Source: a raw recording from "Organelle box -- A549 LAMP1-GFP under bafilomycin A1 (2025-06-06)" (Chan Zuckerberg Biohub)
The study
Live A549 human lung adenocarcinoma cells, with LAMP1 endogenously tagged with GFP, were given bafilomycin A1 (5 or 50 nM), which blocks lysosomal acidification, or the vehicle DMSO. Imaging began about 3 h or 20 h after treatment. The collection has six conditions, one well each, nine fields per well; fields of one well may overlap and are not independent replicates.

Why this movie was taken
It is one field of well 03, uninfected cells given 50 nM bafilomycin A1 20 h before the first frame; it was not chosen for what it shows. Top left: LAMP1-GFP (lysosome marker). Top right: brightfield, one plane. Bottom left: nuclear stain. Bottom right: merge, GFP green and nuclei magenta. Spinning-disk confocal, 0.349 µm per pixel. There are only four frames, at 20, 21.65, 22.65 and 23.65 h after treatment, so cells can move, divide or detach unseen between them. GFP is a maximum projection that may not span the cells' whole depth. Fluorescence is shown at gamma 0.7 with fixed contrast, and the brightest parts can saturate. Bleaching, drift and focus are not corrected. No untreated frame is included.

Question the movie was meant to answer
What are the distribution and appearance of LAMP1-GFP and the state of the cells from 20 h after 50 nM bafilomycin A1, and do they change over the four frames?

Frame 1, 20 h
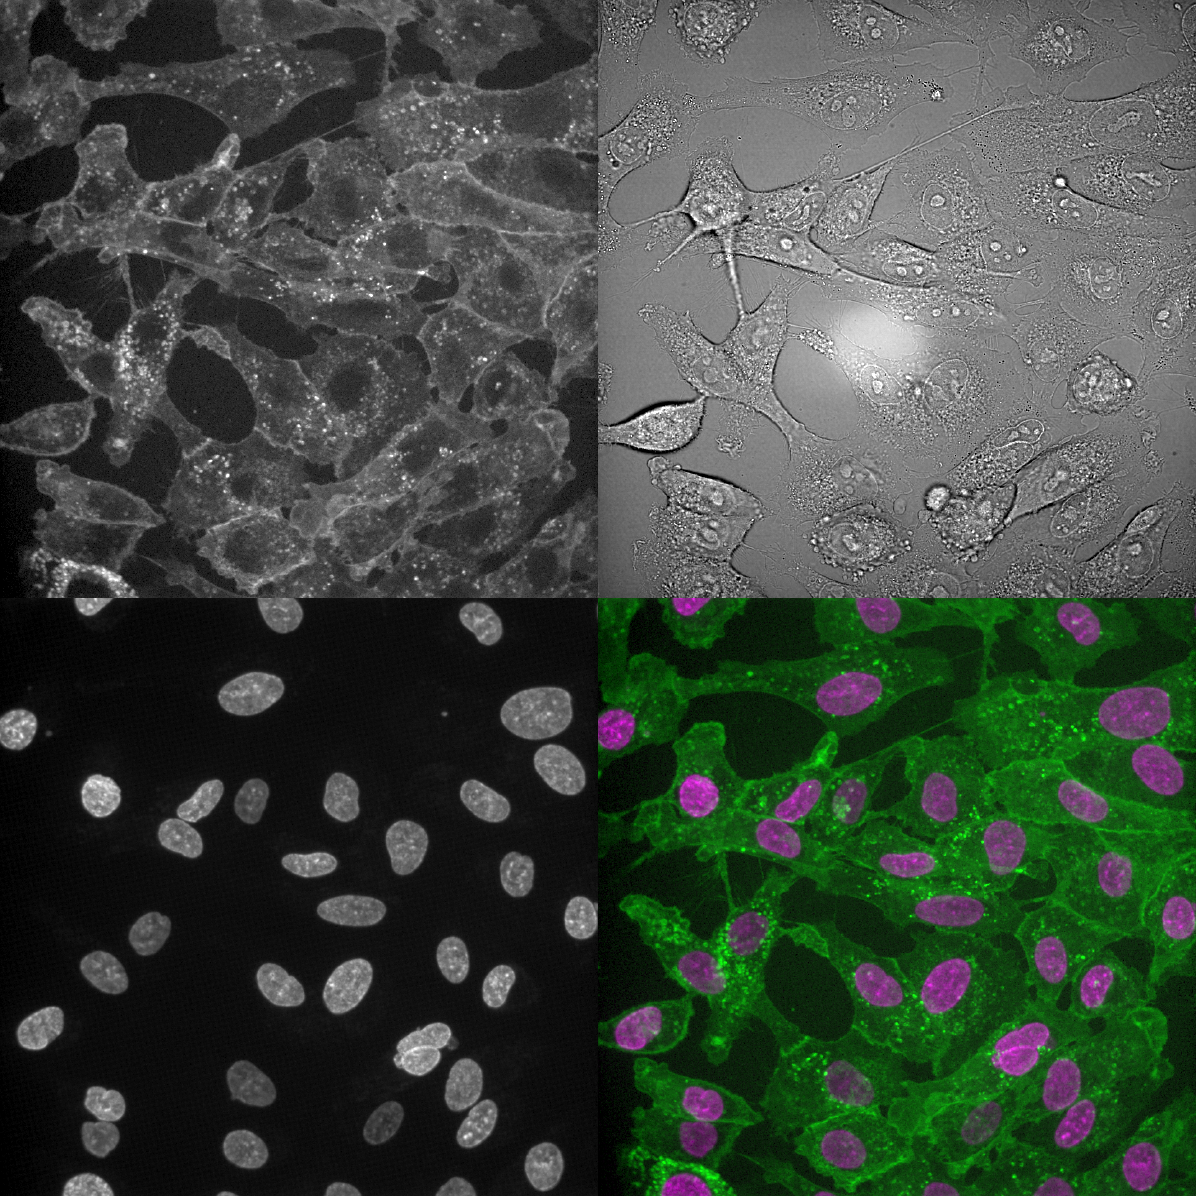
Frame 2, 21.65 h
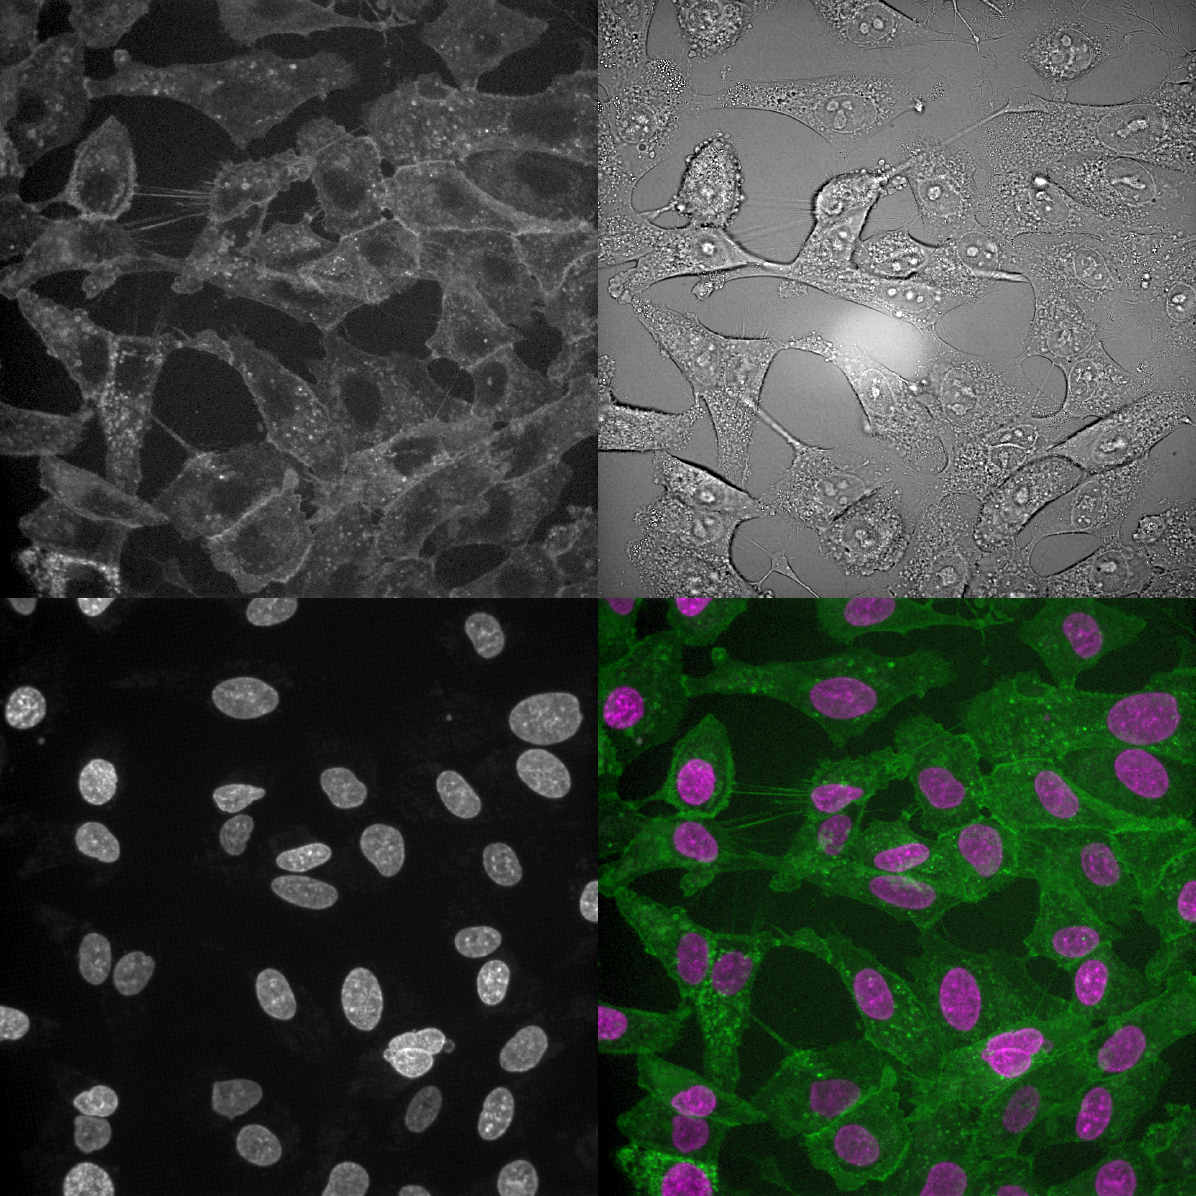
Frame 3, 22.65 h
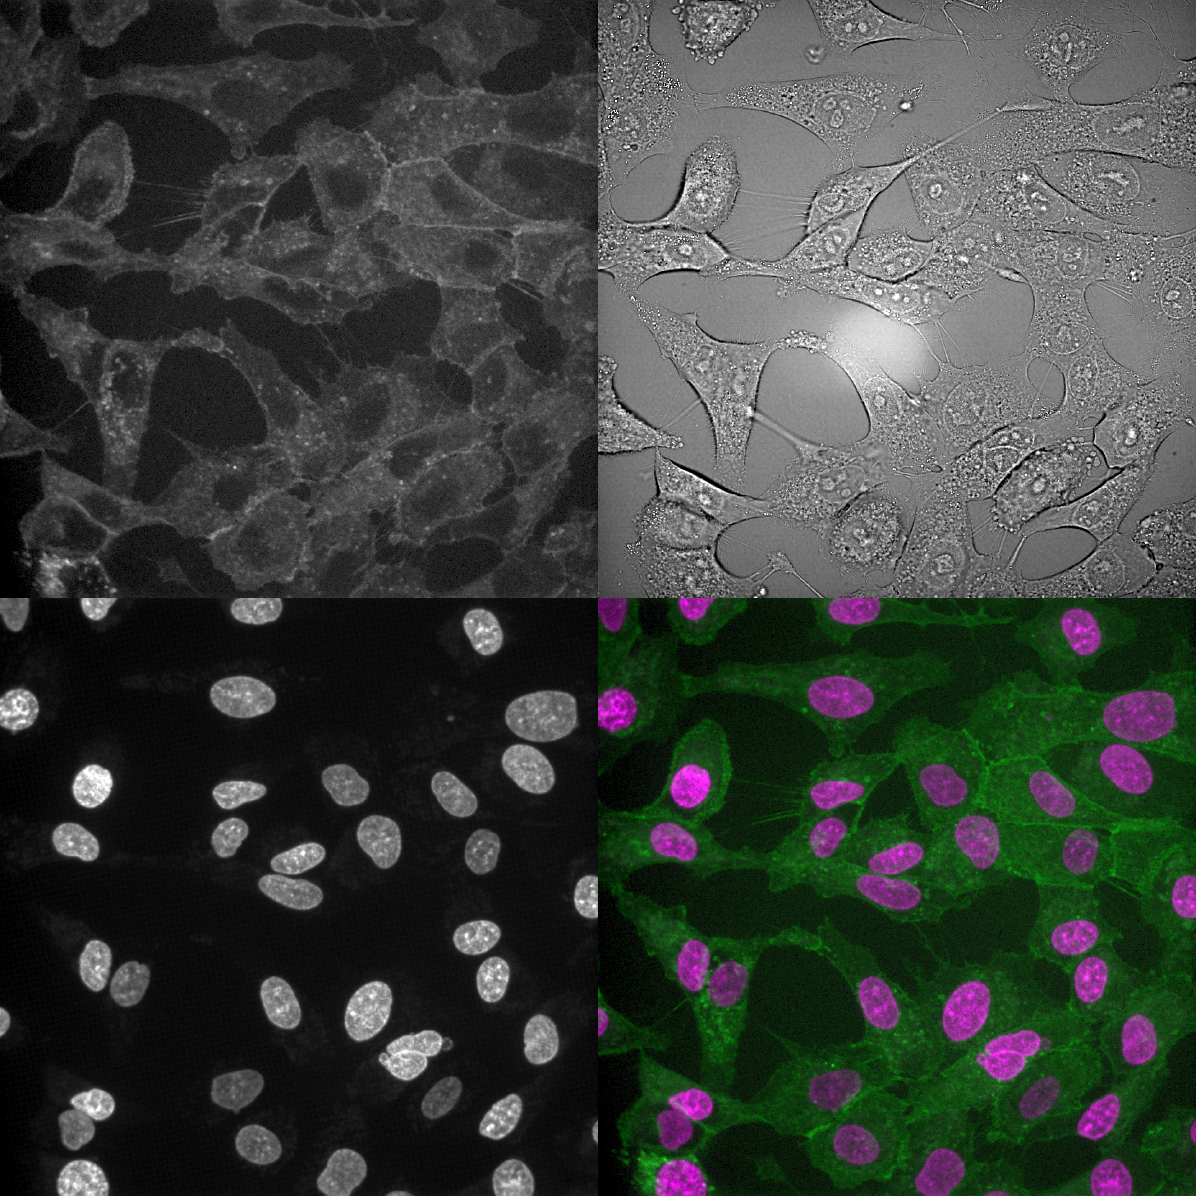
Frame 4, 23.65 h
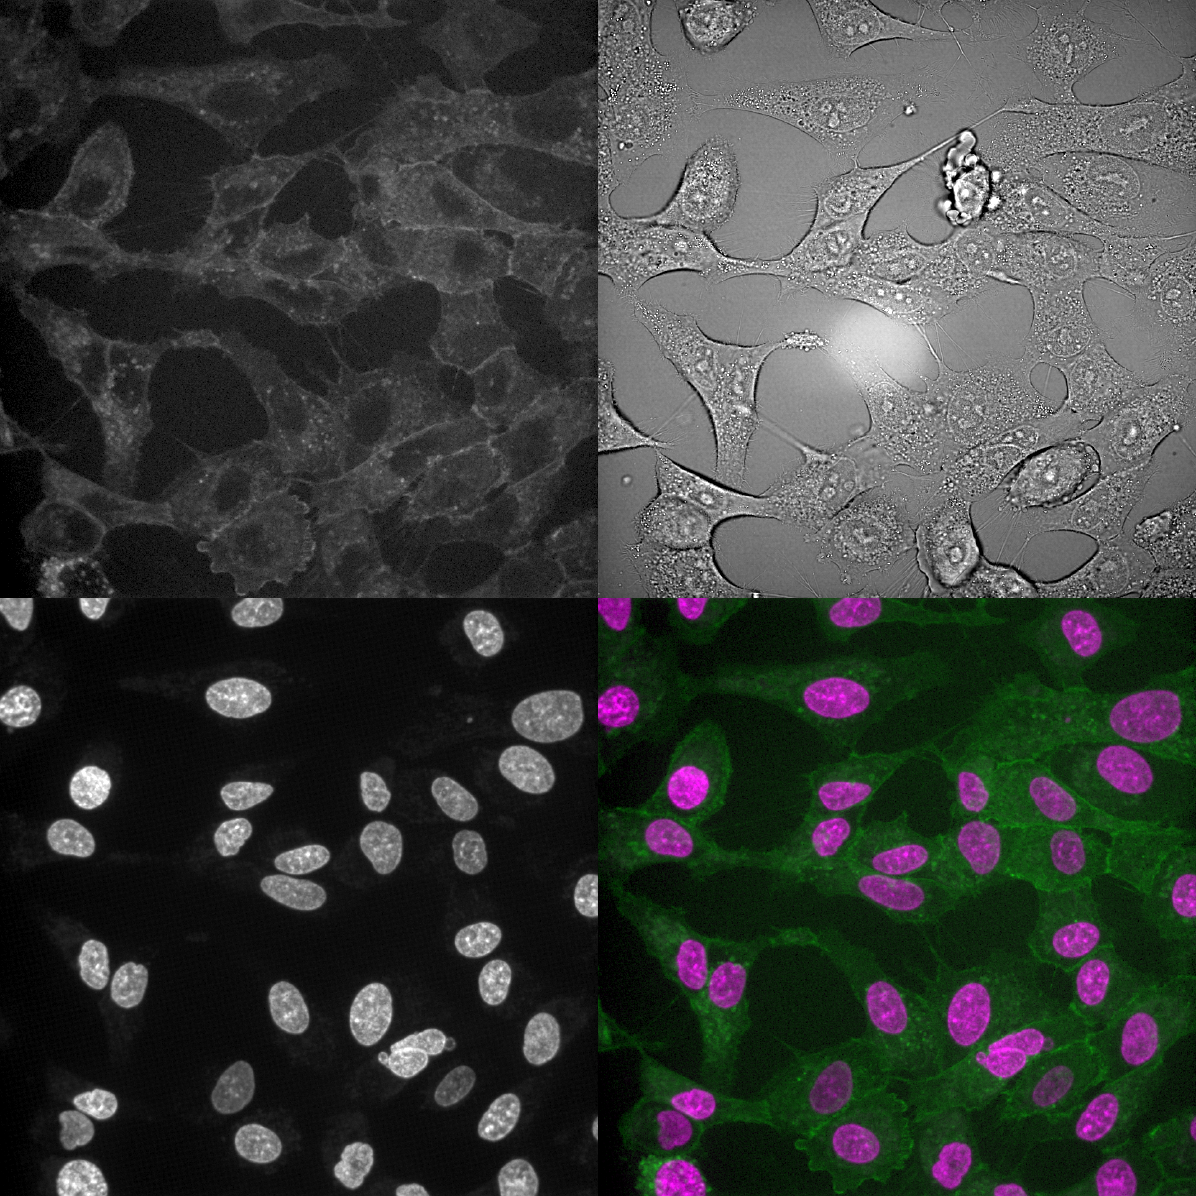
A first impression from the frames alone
Cell movement is front-loaded: nuclei rearrange by 21.65 h, then nearly stop. Seen: between 20 and 21.65 h many nuclei change position or neighbours. The upper-left one jumps away, the lower nucleus of the central pair slides under its partner, and the lower-left nuclei come side by side. Over the next two hours most of these barely move, although one nucleus right of centre keeps drifting. The first interval is only 1.65 times longer, which looks too little to explain the difference. Inference: motility may have been damped by the first light exposures, by a change in medium or temperature, or by late bafilomycin toxicity. Alternatively, the first interval was really longer than labelled. The notes describe continuing migration but not this slowdown.

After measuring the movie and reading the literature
Cell movement slows during a four-frame movie
In this bafilomycin-treated field the nuclei slow step by step, from several micrometres per hour to about one (26 of 34 were slower in the last gap than the first); one of two drug-free fields also slows, so the drug is not clearly to blame, but the cause was not tested.

What could not be tested comes first: no field was spared light, and light dose, environment and exact timestamps are not recorded. The cause therefore stays open.

The slowing itself is real in this field. The median nucleus moved 6.2 µm between 20 and 21.65 h, 1.9 µm in the next hour and 1.0 µm in the last. Unequal gaps do not explain this: 25 of 34 nuclei moved further in the 1.65 h first gap than net over the two hours after it (p=0.0036), and the two equal one-hour gaps also differ (26 of 34, p=0.0061). Overlap of nuclear masks, which needs no linking, rises from 0.52 to 0.77 to 0.86, and a motionless synthetic copy gives 0.04 µm. The first drop is the weaker step: in nuclei of stable area it is 18 of 28, p=0.065. "Nearly stop" is too strong.

Does it need bafilomycin? One of two vehicle fields says no: DMSO from 3 h goes 2.5, 1.3, 1.0 µm/h, 17 of 22 nuclei slower in the last gap than the first (p=0.0053). But this falls to 11 of 16 (p=0.19) in stable-area nuclei, and its second step is not significant. The other vehicle field, DMSO at 20 h, goes the opposite way, slow first, then displaced as cells round and bleb. At 50 nM from 3 h, 18 of 22 nuclei slow at first but not to the end; 5 nM at 20 h shows only a trend, 17 of 24. A fifth movie was out of focus.

I favour the imaging session as the cause at about 50%, with light alone about 30%. Vehicle cells deteriorate during filming, and GFP falls at each exposure in all six readable fields. Against it, stain brightness does not predict slowing in the main movie (rho -0.01) and does so in only one of six fields. Bafilomycin acting late remains possible at about 20%, because the clearest sustained slowing is in its well. Settling after plate transfer is also possible, since there is no earlier baseline.

Motility loss under stronger blue light is known in PC-3 cells (PMC8718804), and V-ATPase inhibitors lower PC-3 migration (PMC5703614). No paper accompanies the record. This is an ordinary caution: speeds in later frames should not be read as a drug effect, nor confidently as phototoxicity. Each condition is one well, so comparisons are descriptive.

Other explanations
1. Bafilomycin effect developing during filming, about 20%. For: the clearest sustained slowing is in the 50 nM 20 h well (main and, by inference, other3), and V-ATPase inhibitors lower PC-3 migration (PMC5703614). Against: DMSO 3 h declines too (17/22), and a change within 3.65 h after 20 h of drug needs a late onset.
2. First gap longer than labelled, about 10%. For: no per-frame timestamps. Against: the two later gaps, both labelled 1 h, differ (26/34, p=0.0061); DMSO 20 h has its HIGHEST overlap in gap 1 (Dice 0.85), though its cells may simply be slow.
3. Recovery from plate transfer or settling, with faster movement at the start rather than later damping, about 10%. Frame 1 is the first record, so no earlier baseline exists to exclude it.
4. Tracking, drift or persistence artefact, under 5%. Against: synthetic null, mask overlap, smaller net displacement over 2 h than over 1.65 h.
5. Crowding or contact inhibition, about 5%. Nucleus counts in the main movie are constant (37-38); contact was not measured.

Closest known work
Nearest: PMC8718804 (opened). PC-3-GFP cells under blue light; speed rises at moderate intensity and falls significantly at 163-662 mW/cm2, the effect growing with observation time. Same: motility loss as a phototoxicity readout. Differs: cell line, controlled intensities, 24 h dense imaging, no nuclear dye. Left as new: at most that a few spaced confocal frames of A549 coincide with slowing in some fields of this archive.
PMC5703614 (opened): V-ATPase inhibitors cut PC-3 migration and invasion by about 50% or more. Differs: compared with untreated, not within a session.
PMC11468280 (opened): Hoechst and its excitation can impair live cells; 57 nM inhibits proliferation. No motility in the passages read.
PMC4611486 (opened): 405 nm irradiation disrupts actin and microtubules, under a far harsher exposure regime.
PMC10620154, PMC11567556 (abstracts only): phototoxicity in mitosis and organoids.

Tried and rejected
Within-field dose test: stain in frame 1 against slowing gave rho -0.01, -0.52, -0.21, +0.40, -0.40, -0.29 in main, other3, 5 nM 20 h, DMSO 20 h, DMSO 3 h, 50 nM 3 h; only other3 is significant, so it does not establish dose dependence. Stain in frame 2 against gap-2 speed is negative in 5 of 6 (4 with p<=0.03), but could reflect cell shape or ploidy. Stable-area nuclei: 50 nM 3 h and DMSO 20 h keep only 4 and 2 chains, too few to use. Field overlap as a double-dose test: not established (best match 0.61 in 40 px strips, falling when wider). GFP strip profiles showed no clear edge doubling. Brightfield registration was unreliable because of the fixed bright spot. Field 000000 is out of focus; its numbers are discarded. A lobed nucleus in DMSO 3 h resembled arrested mitosis but looks misshapen and interphase-like, so is not used. A protective effect of long bafilomycin was not pursued: DMSO 3 h also survives, and each condition is one well.

